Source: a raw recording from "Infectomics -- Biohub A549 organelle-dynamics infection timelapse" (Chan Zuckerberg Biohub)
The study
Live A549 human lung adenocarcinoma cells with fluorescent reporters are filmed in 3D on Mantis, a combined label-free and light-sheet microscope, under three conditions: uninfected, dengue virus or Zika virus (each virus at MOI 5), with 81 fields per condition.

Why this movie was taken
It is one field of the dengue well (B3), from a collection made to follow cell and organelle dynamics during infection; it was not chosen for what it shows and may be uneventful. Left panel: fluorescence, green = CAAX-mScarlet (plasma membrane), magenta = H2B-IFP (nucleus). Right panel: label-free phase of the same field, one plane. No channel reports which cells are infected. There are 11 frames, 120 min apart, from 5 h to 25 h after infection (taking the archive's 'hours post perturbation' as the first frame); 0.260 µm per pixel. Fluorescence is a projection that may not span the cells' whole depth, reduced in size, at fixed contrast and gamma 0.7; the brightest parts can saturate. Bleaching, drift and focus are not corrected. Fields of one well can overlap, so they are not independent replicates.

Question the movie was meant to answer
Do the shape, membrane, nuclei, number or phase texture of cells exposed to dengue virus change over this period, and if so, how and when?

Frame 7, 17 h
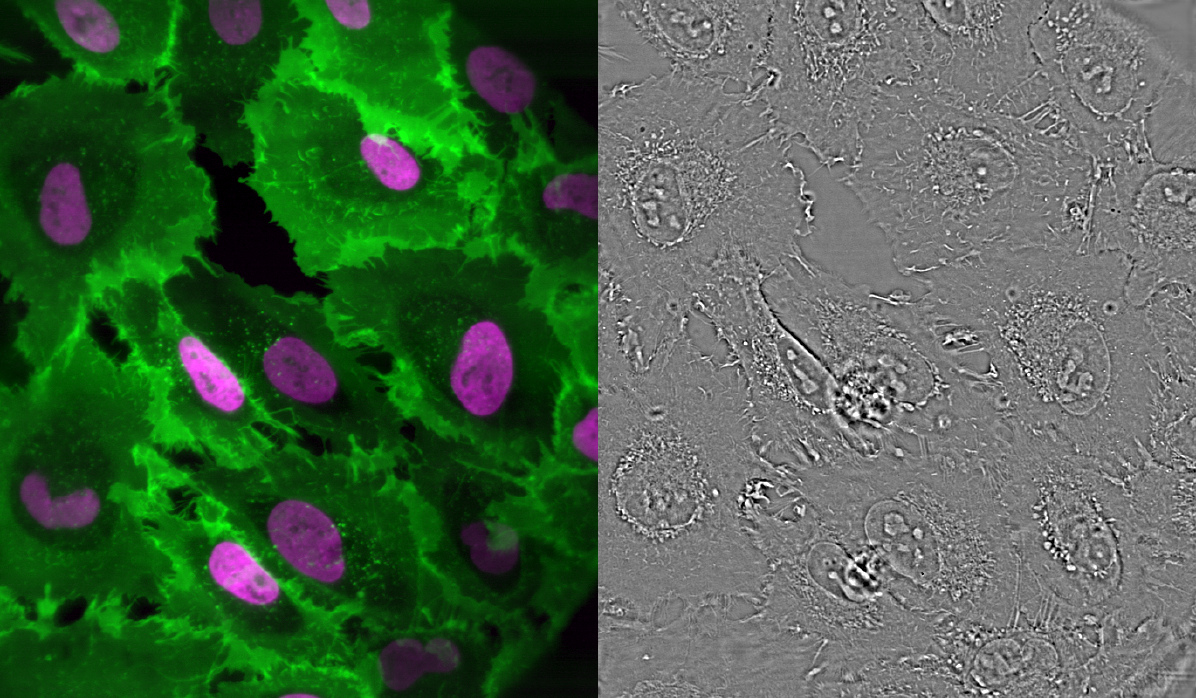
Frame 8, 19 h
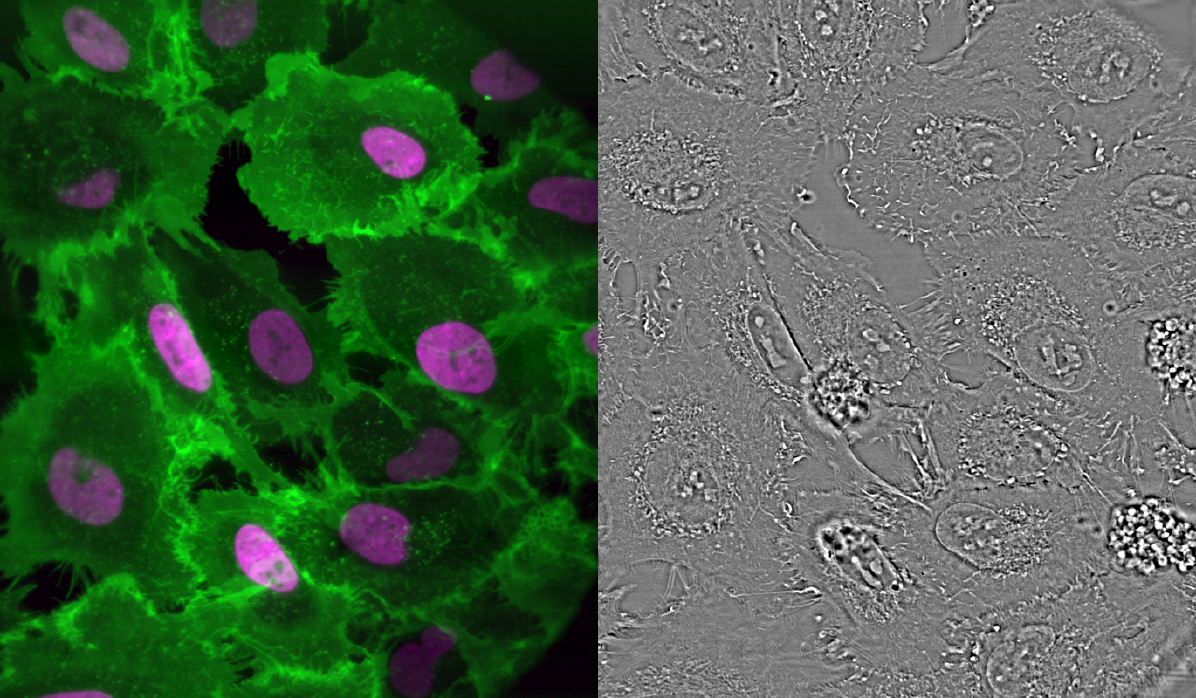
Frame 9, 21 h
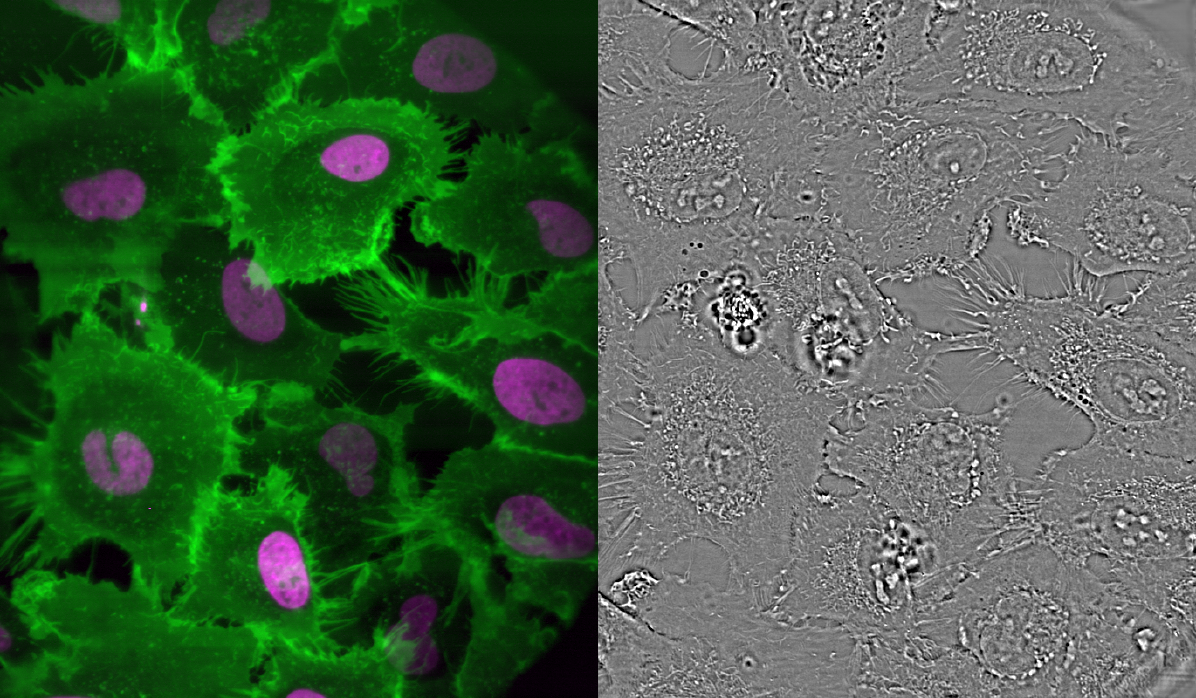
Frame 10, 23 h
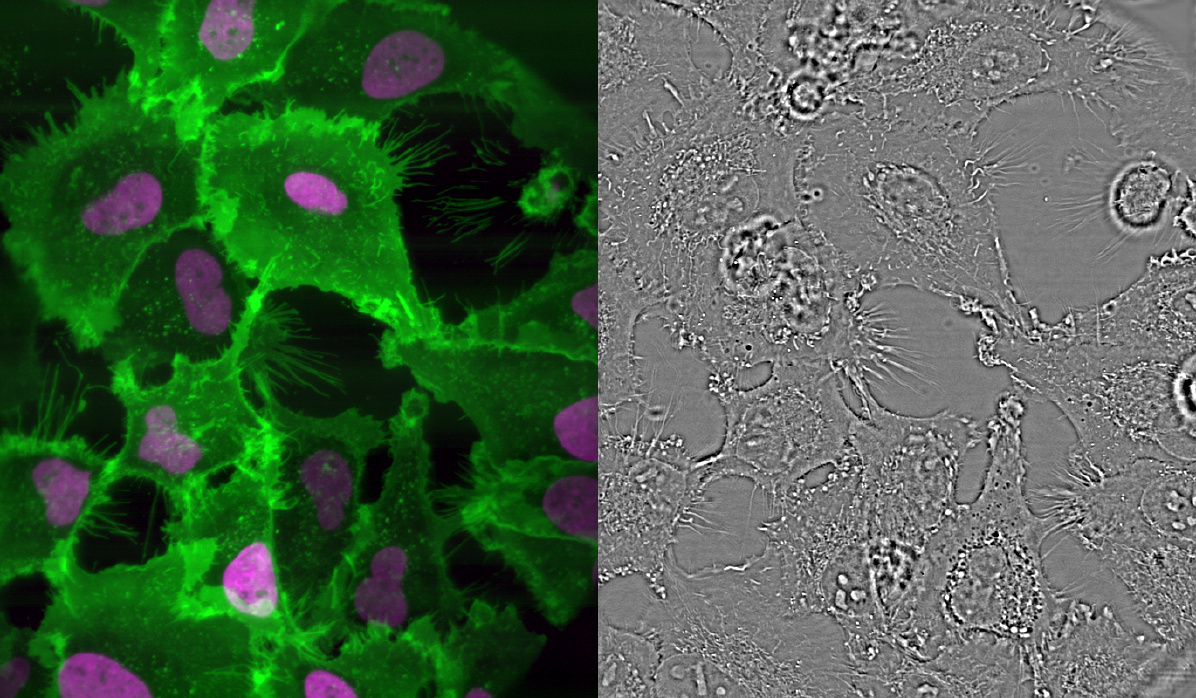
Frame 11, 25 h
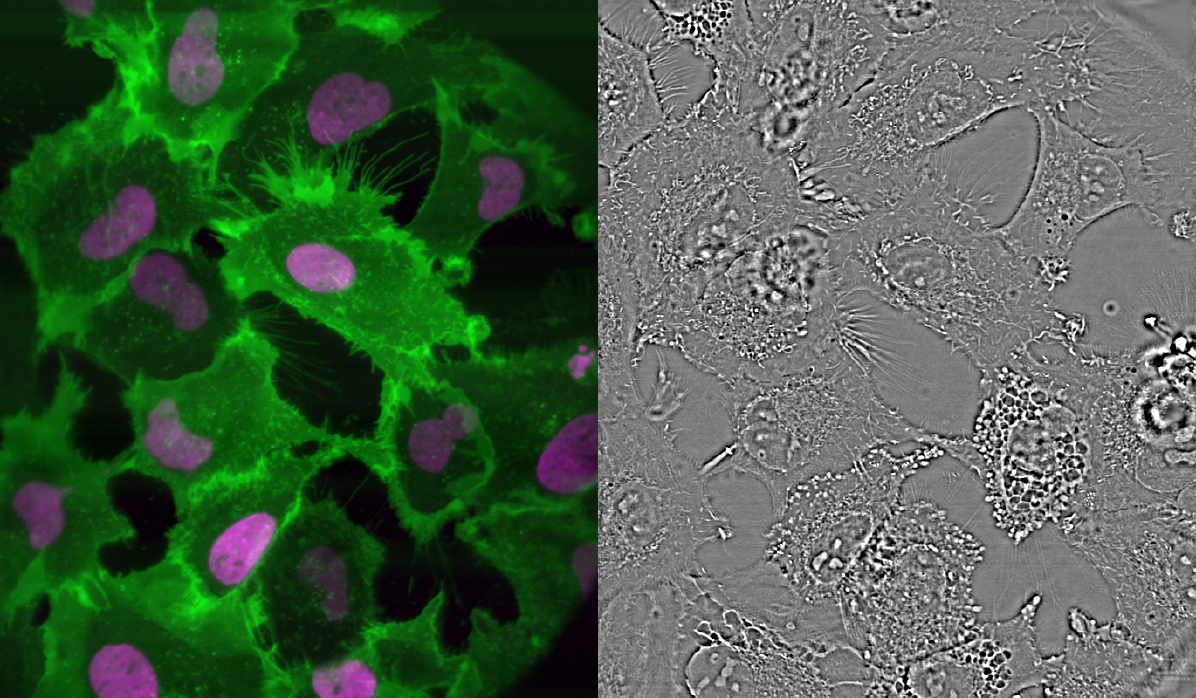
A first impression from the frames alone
A progressively cleft nucleus becomes two lobed nuclei joined by a chromatin thread: faulty mitosis or splitting of an interphase nucleus. Frames: this H2B nucleus is a horseshoe at 17 h, a notched oval at 19 h and deeply cleft at 21 h, while its cell stays flat. By 23 h two smaller spread cells with lobed nuclei lie about 30 µm apart, joined by a strand with a faint H2B spot; at 25 h a thin, beaded H2B thread joins them. Knowledge: a chromatin bridge usually follows missegregation, but rounding, mitosis, cytokinesis and re-spreading would all have to fit within about two hours. Inference: a fast, imperfect division remains the most likely reading, but the cleft before separation and the contraction of the layer leave open a rarer route, in which a lobed interphase nucleus and its cell are pulled into two pieces. An uninfected field also shows an H2B-joined pair, so a viral cause is unsupported.

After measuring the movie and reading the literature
Dented nucleus, then two daughters joined by chromatin
In one cell a notched nucleus is replaced two hours later by two flat cells with lobed nuclei, joined at the last frame by a thin histone-labelled thread, most likely because the cell divided imperfectly between two frames, as uninfected cells in the same dataset also appear to do.

The division was not filmed, so what follows about mechanism is inference from one cell. At 21 h a large, flat A549 cell in the dengue well holds one nucleus with a deep slit. At 23 h two flat cells stand in its place, with lobed nuclei of nearly equal area 30 µm apart; at 25 h a thin, beaded H2B thread joins them.

The pair is plain. The thread is less so. At 25 h it beats all 300 random paths after membrane bleed-through is removed and ranks second of 25 nucleus pairs, behind a path that probably shares it; but among 368 pairs in 10 frames, 2 with no recognised bridge score higher. At 23 h it is not detected by either path test.

The 'progressive' cleft fails. The nucleus is a horseshoe at 17 h, an almost full oval at 19 h and slit at 21 h, with areas 190, 294 and 250 µm2. Another nucleus loses and regains half its visible area, so the limited projection probably accounts for part of the shape.

Can a division fit in two hours and leave flat cells? In uninfected other7 a flat cell with one nucleus is two spread daughters in the next frame, then bridged for many hours before the nuclei come back together. In uninfected other6 one nucleus becomes two lobed nuclei 31 µm apart in one interval, and other8 has a probable third case. In dengue-well other5 a filmed division leads to a bright H2B thread. Lobed nuclei follow filmed mitoses, and three hand-picked notched nuclei precede division. These are examples, not rates, and the full chain was found in 0 of 5 other movies.

Against this, the summed H2B rises about 1.55-fold, above the comparison divisions. Neither route predicts that; projection depth and segmentation may explain it, so the measure decides nothing. Tearing of an interphase nucleus is not strictly excluded but is not needed: the cleft was not steadily deepening and each daughter is itself lobed. A neighbour crawling in is unlikely given the matched nuclei nearby and the thread.

Bridges after division and their fate in interphase are well described (PMC8160109), as are inward nuclear deformations before envelope breakdown (PMC10338514). The record has no paper and does not mention the event. The cause of the dent and any role of dengue are untested; a clear bridge in an uninfected well shows that virus is not required. This is best filed as an ordinary imperfect division seen at coarse time resolution.

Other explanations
1. Interphase nucleus and cell pulled apart (amitosis), about 2%. For: cleft before separation, gaps opening in the layer, no mitotic figure. Against: the cleft was not steadily deepening, each daughter is itself lobed rather than half a horseshoe, and mitosis is seen or inferred to do the same in other cells. Needs minute-scale frames with lamin and tubulin; cannot be run here.
2. Normal mitosis with no chromatin bridge, the 25 h thread being membrane or chance, about 5%. For: negative 23 h tests, 2 unbridged pairs elsewhere score higher. Against: pointed nuclear corners, bead, bleed-through subtraction.
3. Second nucleus from a neighbour, about 2%. For: the left daughter is near the field edge and frames are 2 h apart. Against: other nearby nuclei have matches in frames 9-10 (matched by eye) and the thread.
4. Parent already binucleate, nuclei overlapping, about 1%. For: other4 has a membrane-separated pair from 13 h that shows a faint strand on parting at 23-25 h. Against: a single continuous body at 15 h and a continuous base under the slit at 21 h.
5. Virus-induced missegregation: untested (compatible with a mitosis); no infection marker, one event, and a clear bridge occurs in an uninfected well.

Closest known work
Nearest, opened in passages: PMC8160109, review of chromatin bridges. Same: bridges left from division link daughters, may be broken by actomyosin force or cut after nuclear-envelope rupture in interphase, and unresolved ones can end in binucleation. Differs: not about A549 or dengue. What is left as new: nothing beyond one more instance.
PMC10338514 (opened in passages): HeLa nuclei show inward deformations in late G2 and prophase, ending in envelope breakdown. Same: inward dents before division. Differs: not a horseshoe or slit followed over 4 h at 2 h steps.
PMC10509460 (opened in passages): a far-red DNA dye causes severe anaphase bridges; H2B-RFP controls divided normally. Differs: the label here is H2B-IFP, with no DNA dye stated.
PMC11394378 (opened in passages): commentary on amitosis by nuclear budding from giant polyploid cells. Differs: asymmetric budding, not near-equal splitting.
PMC10322708 (NOT opened; abstract): chromosome bridges and micronuclei with long-term live imaging.
PMC5180086 (NOT opened; abstract): Zika and mitotic abnormalities in neural progenitors; different virus and cell.

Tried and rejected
Straight-line thread test missed the curved other7 bridge, a failed positive control; replaced by minimum-cost paths, which found it, and by a between-nuclei test, which ranked the obvious bridges first but put the faint other4 bridge third and gave 11 unrecognised pairs at z 2.5 or more. A line across the undivided frame-9 cell gave z 1.22 (3% of null), so values near 1.2 count as noise. Integrated H2B was rejected as a splitting-versus-mitosis test; several first control ratios were spoiled by merged nuclei and redone by watershed, which still split some lobed nuclei. Bridge frequency, dengue against uninfected, was not tested: too few events, one well each. One search for flavivirus effects on chromosome bridges found no match beyond the Zika paper.

